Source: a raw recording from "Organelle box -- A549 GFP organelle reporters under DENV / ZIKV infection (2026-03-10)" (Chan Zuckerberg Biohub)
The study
Live A549 human lung adenocarcinoma cells, each well carrying one GFP-tagged organelle marker, were imaged in 3D every 6 h on a spinning-disk confocal. There were two uninfected wells, one Dengue-infected and one Zika-infected well per marker, so organelles could be followed with and without virus. For this marker the archive holds 31 uninfected, 16 Dengue and 16 Zika fields.

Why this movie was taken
It is one uninfected control field (well B4), with no virus added. Left: GFP-tagged SLC3A2, a plasma membrane marker, as a maximum projection that may not span the full cell depth; gamma 0.7, fixed contrast, and the brightest parts can saturate. Right: label-free phase, reconstructed from brightfield, one plane. Scale 0.353 µm per pixel, no scale bar. Only 4 frames, at 0, 6, 12 and 18 h after the first; cells can move, divide or detach unseen between them. In the infected wells filming began a few hours after virus was added; the dose is not given. Bleaching, drift and focus are uncorrected. Nobody chose this field for what it shows, and it may be uneventful.

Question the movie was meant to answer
Without virus, do cell number, cell shape, cell arrangement and the SLC3A2-GFP signal change over 18 h, and if so how, as a baseline for the infected wells?

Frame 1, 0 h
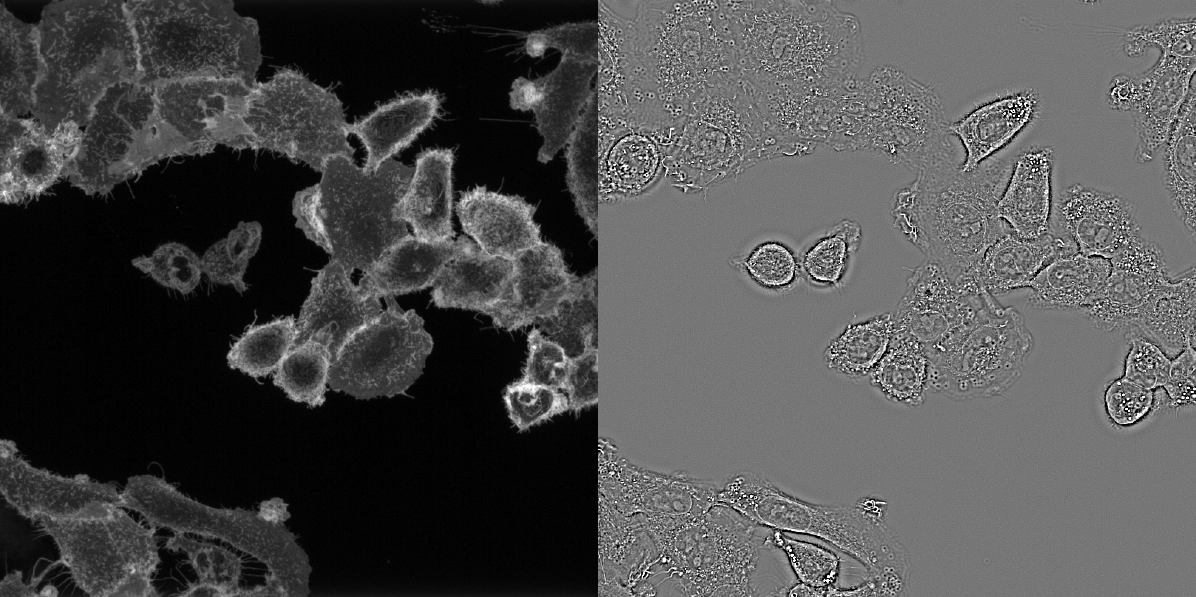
These A549 cells, a lung adenocarcinoma line of alveolar epithelial origin, carry GFP on SLC3A2 (CD98 heavy chain), a single-pass glycoprotein. In other work it pairs with light chains such as LAT1 and xCT, brings these amino-acid transporters to the surface, and associates with β1 integrins (PMC10562705), linking nutrient uptake to adhesion. The marker therefore traces the plasma membrane, and its signal reflects both protein amount and how much membrane is folded or stacked along the optical axis. Dengue and Zika could alter surface traffic, shape or survival, so this virus-free field tests how much cells change through growth, division and migration alone.

At the start the culture is subconfluent, covering a little under half the field, with adherent islands separated by bare substrate. Broad, flat cells show even, dim SLC3A2 dotted with short microvillus-like projections, while compact, phase-bright cells carry brighter, spiky rims, probably because their membrane is steeper and more folded. Neighbours share brighter borders where two membranes meet or overlap. Thin fibres trailing from a cell near the upper right suggest recent retraction. At the left edge of the upper-left sheet one cell is already rounded and phase-bright, possibly in mitosis. Two small, rounded, equally dim cells sit in the gap, touching through a narrow neck with their protrusions pointing apart: probably recent daughters, though poorly attached neighbours could look alike. One compact cell at the right-hand island also has bright internal rings, possibly endocytic vacuoles or membrane infoldings.

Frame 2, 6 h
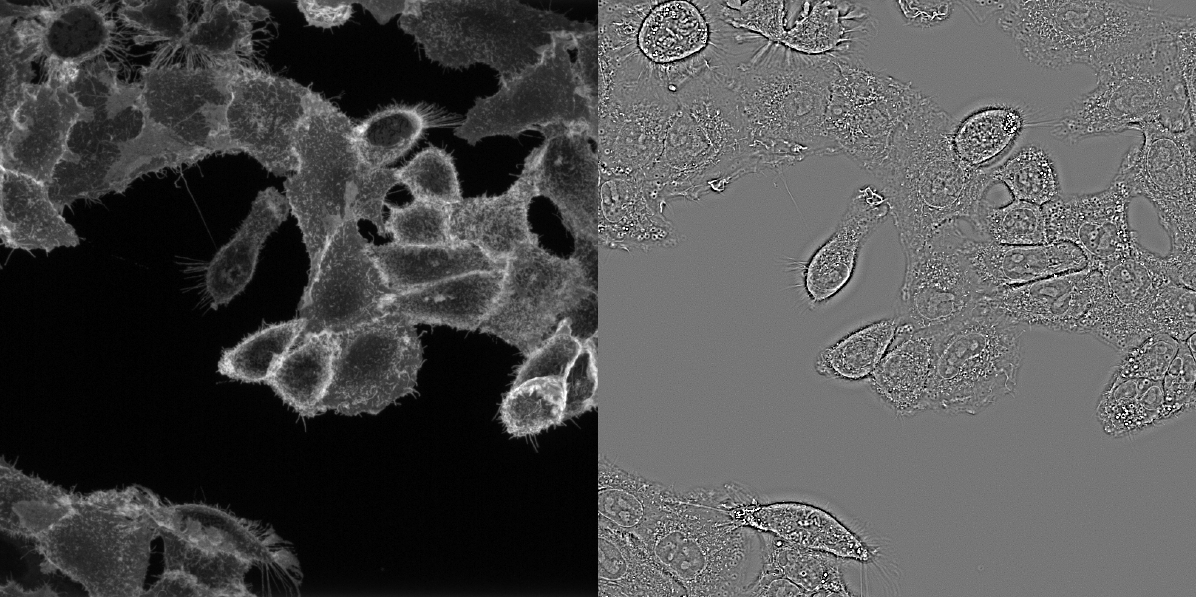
The uninfected cells are remodelling their adhesions and contacts, and the central and right-hand islands have joined into a nearly continuous sheet around several small holes, as cell cover rises from about 46% to 53% of the field. Several formerly compact cells there are flatter, with straight SLC3A2-rich borders between them, probably from spreading and tighter apposition. At the left edge, the rounded cell has been replaced by flat cells meeting at one such border, and a single columnar cell in the right-hand group appears to be replaced by two small adjoining ones; both changes fit division and respreading, though neither was caught.

Elsewhere, cells are pulling in. The cell above the central island and one at the lower edge have shortened, leaving fans of SLC3A2-lined retraction fibres where their edges had been anchored; the first has also rounded and lost its visible nuclear outline, so it may be entering mitosis. In the upper left, a large flat cell has become round and phase-bright with radial fibres, which suggests mitotic rounding. Beside it, two spiky cells face each other across a narrow cleft, fans of fibres around them, probably daughters just separating or respreading. Without a DNA marker, none of these is certain.

The compact cell that had internal rings now shows two nuclear outlines within one SLC3A2 boundary, so it is probably binucleate; when that arose is unknown, because its nuclei were not resolved before.

Where the two rounded cells sat, one elongated, equally dim cell now has a ruffled end toward the island and fibres behind, as in directed migration. If it is one of the pair, it was not simply poorly attached; the other's fate is unseen. SLC3A2 brightness within cells shows no clear shift.

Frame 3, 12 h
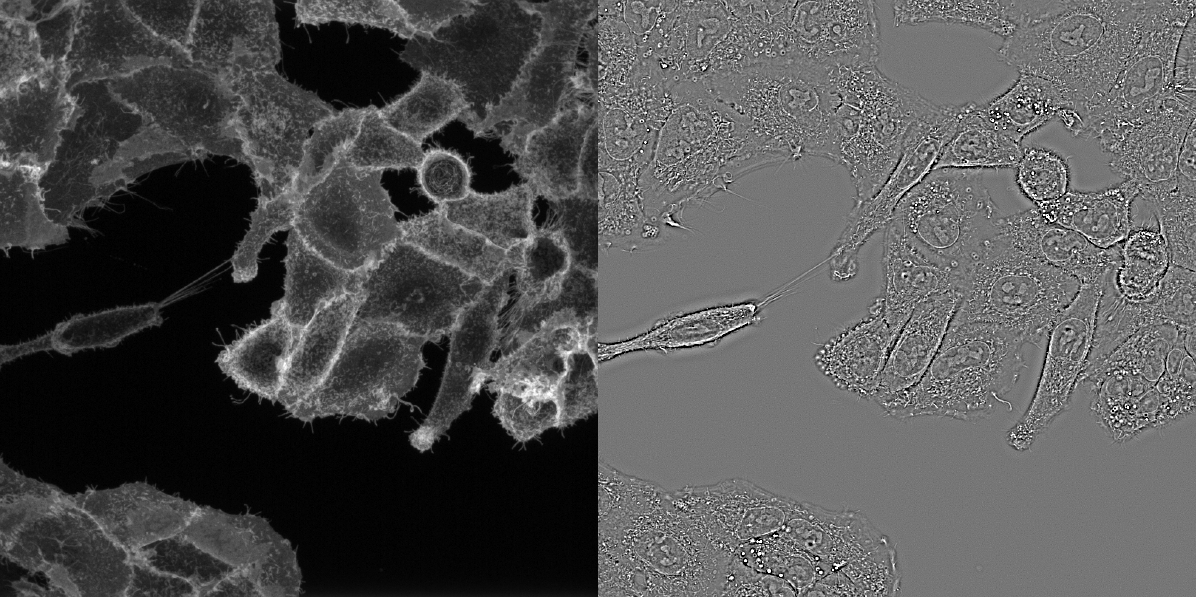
The uninfected cells keep dividing and respreading while the sheet rearranges, and cell cover reaches about 61% of the field. At the upper left, the rounded cell and its spiky neighbours are gone and flat cells with straight SLC3A2-rich borders fill their place. This fits rounding for mitosis followed by respreading, though departure is possible. The retracted cell above the central island is replaced by two similar-sized, adjoining cells, perhaps its daughters, and the island at the lower edge of the field has respread to a broad, smooth edge.

Two other cells have rounded up within the sheet. The one beside retraction fibres is elongated with a slight waist, and label-free phase shows two dense bands facing each other about 13 µm apart where 6 h earlier there was a single large nucleus. These are probably separated chromosome sets, so it is likely in late anaphase. The other has a smooth bright rim and is intact, but no chromosome figure can be made out; interphase cells also round up when adhesion is partly lost (PMC10165398).

The lone elongated cell now lies farther from the island, with thin fibres stretching back to a blunt protrusion from a spindle-shaped cell in the sheet. If it is the same cell, as its equally dim SLC3A2 suggests, it reversed, so the earlier inward migration did not persist. Another cell extends a ruffled, SLC3A2-bright tip into the lower gap. The crowded right-hand cluster, including its probable binucleate cell, stays brighter than most cells, probably from stacked membrane, without a clear overall shift.

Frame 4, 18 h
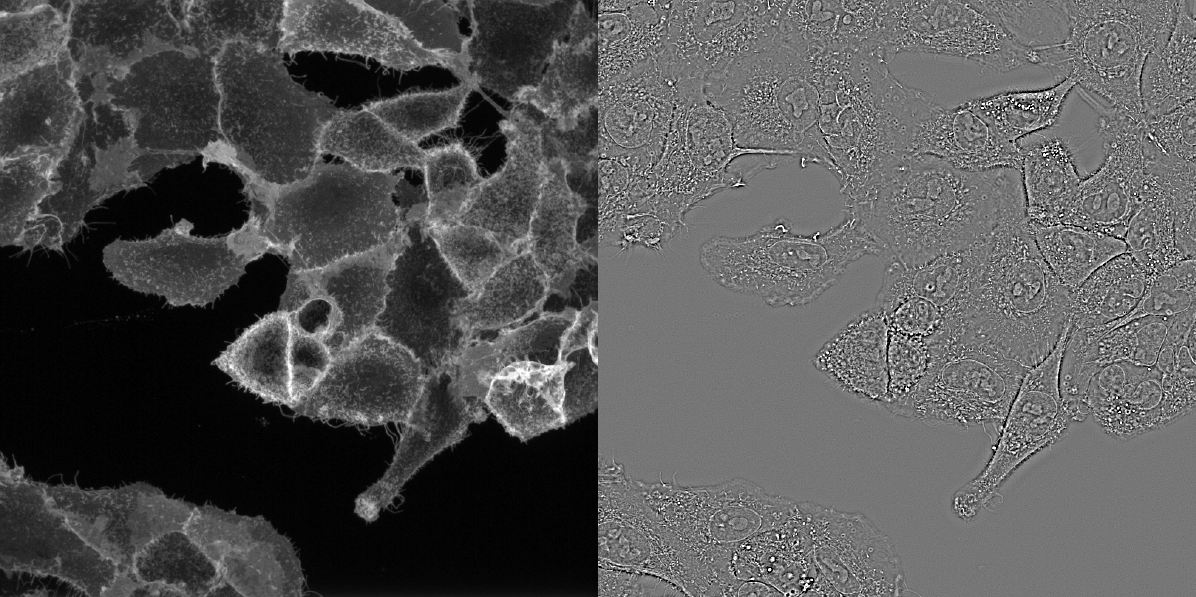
The uninfected cells keep dividing and spreading, and the sheet fills in from within, to about 66% of the field. The probable anaphase cell of 12 h has been replaced by flat cells, each with a visible nucleus, meeting at SLC3A2-rich borders, as expected if it completed division. The other round cell has been replaced by a single compact, partly respread cell at the same place, with no second new cell beside it; it did not visibly die, but nothing shows that it divided. At the lower edge of the central sheet, the elongated cell beside the triangular one is replaced by two small, domed cells side by side, probably daughters that have not yet respread.

Neighbours have roughly halved the upper gap, from about 1,000 to 500 µm². The cell with the SLC3A2-bright tip has moved that tip about 30 µm further into the lower gap while keeping contact with the sheet, so its protrusion has persisted. A broad, flat cell now touches the sheet near the former blunt protrusion. Its SLC3A2 is about twice as bright per area as the lone cell's and close to the protrusion's, and the spindle-shaped cell that owned the protrusion is no longer in its old place, so that cell has probably crawled out and spread. A faint dotted membrane trail runs along the lone cell's old position toward the field's edge, which suggests the lone cell left the field.

SLC3A2 still varies with cell shape and crowding; averaged over cell-covered area it is only about 9% above its level at the start, too small to separate from changes in shape and focus. Infected wells must therefore be judged against substantial rounding, retraction and local brightening that occur without virus.

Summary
SLC3A2 is a surface glycoprotein that, in other work, carries amino-acid transporters to the membrane and associates with integrins (PMC10562705). Here it outlines how uninfected A549 cells adhere, round up and spread. At 0 h the cells form separate islands of broad, dim cells and compact, brighter ones, and one cell at the left edge is already round. By 6 h flat cells occupy its place and the central and right-hand islands have joined, while other cells have pulled in along retraction fibres and one has rounded in the upper left beside a probable daughter pair. By 12 h flat cells fill that site, and two more have rounded within the sheet; one shows two opposed dense bands in phase, probably late anaphase. By 18 h flat nucleated cells replace it, the other has respread only as one compact cell, and two small domed cells, probably daughters, sit at the lower edge of the central sheet. Division is therefore the likeliest cause of most of the rounding, but not of every case. Single cells also move into open space: one dim elongated cell moves away between 6 and 12 h and has probably left the field by 18 h, and another extends a ruffled tip into the lower gap at 12 and 18 h. A large gap remains throughout.

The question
The movie answers it largely for this field. Cell shape and arrangement clearly change without virus: islands merge between 0 and 6 h, rounded cells at 0, 6 and 12 h are later replaced by flatter ones, and the upper gap halves from 12 to 18 h. Cell cover rises steadily, from about 46% to 53, 61 and 66% of the field. Three other uninfected fields also fill in (44 to 70%, 31 to 57% and 41 to 63%). Cell number probably rises: an approximate count by eye gives the mid-30s at 0 h and about 40 at 18 h, uncertain by several because borders are hard to read and cells cross the field's edges. Total SLC3A2-GFP rises by about half, mostly because more area is covered; per cell-covered area it rises about 9%, and 7 to 17% in the other three uninfected fields. Crowding, shape, focus or expression could each cause so small a rise. Locally it is brighter in compact cells, at contacts and in the right-hand cluster. No obvious cell death appears, but fields of one well are not independent and four fields cannot set the normal range.

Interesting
1. The right-hand cluster keeps a compact, SLC3A2-bright cell with internal rings or folds at all four times, and from 6 h on phase shows two nuclear outlines within its one SLC3A2 boundary. It is probably binucleate, from failed cytokinesis or fusion before or early in the movie; two tightly overlapping cells are the alternative. The bright folds could be stacked membrane, endocytic vacuoles or higher expression. A DNA dye, an endocytic tracer and full z-stacks could separate these.

2. Smooth, evenly bright patches without microvillus-like dots lie along some flat cell edges, beside the free edge of the upper-left sheet at all four times and beside the upper gap at 18 h. They are probably thin lamellae or overlapping cells, where several membranes fall within one optical section. I am moderately confident; mixed labelled and unlabelled cells with z-stacks would test this.

3. The dotted SLC3A2 trail at 18 h follows the band the lone cell occupied at 12 h and is absent there at 0 and 6 h. It could be retraction-fibre remnants or migrasomes, vesicles that grow on retraction fibres and are left behind when these break (PMC5674152), leaving surface protein on the substrate. The trail is visible, but which of these it is remains uncertain. Imaging every few minutes with a migrasome marker such as TSPAN4 would help.

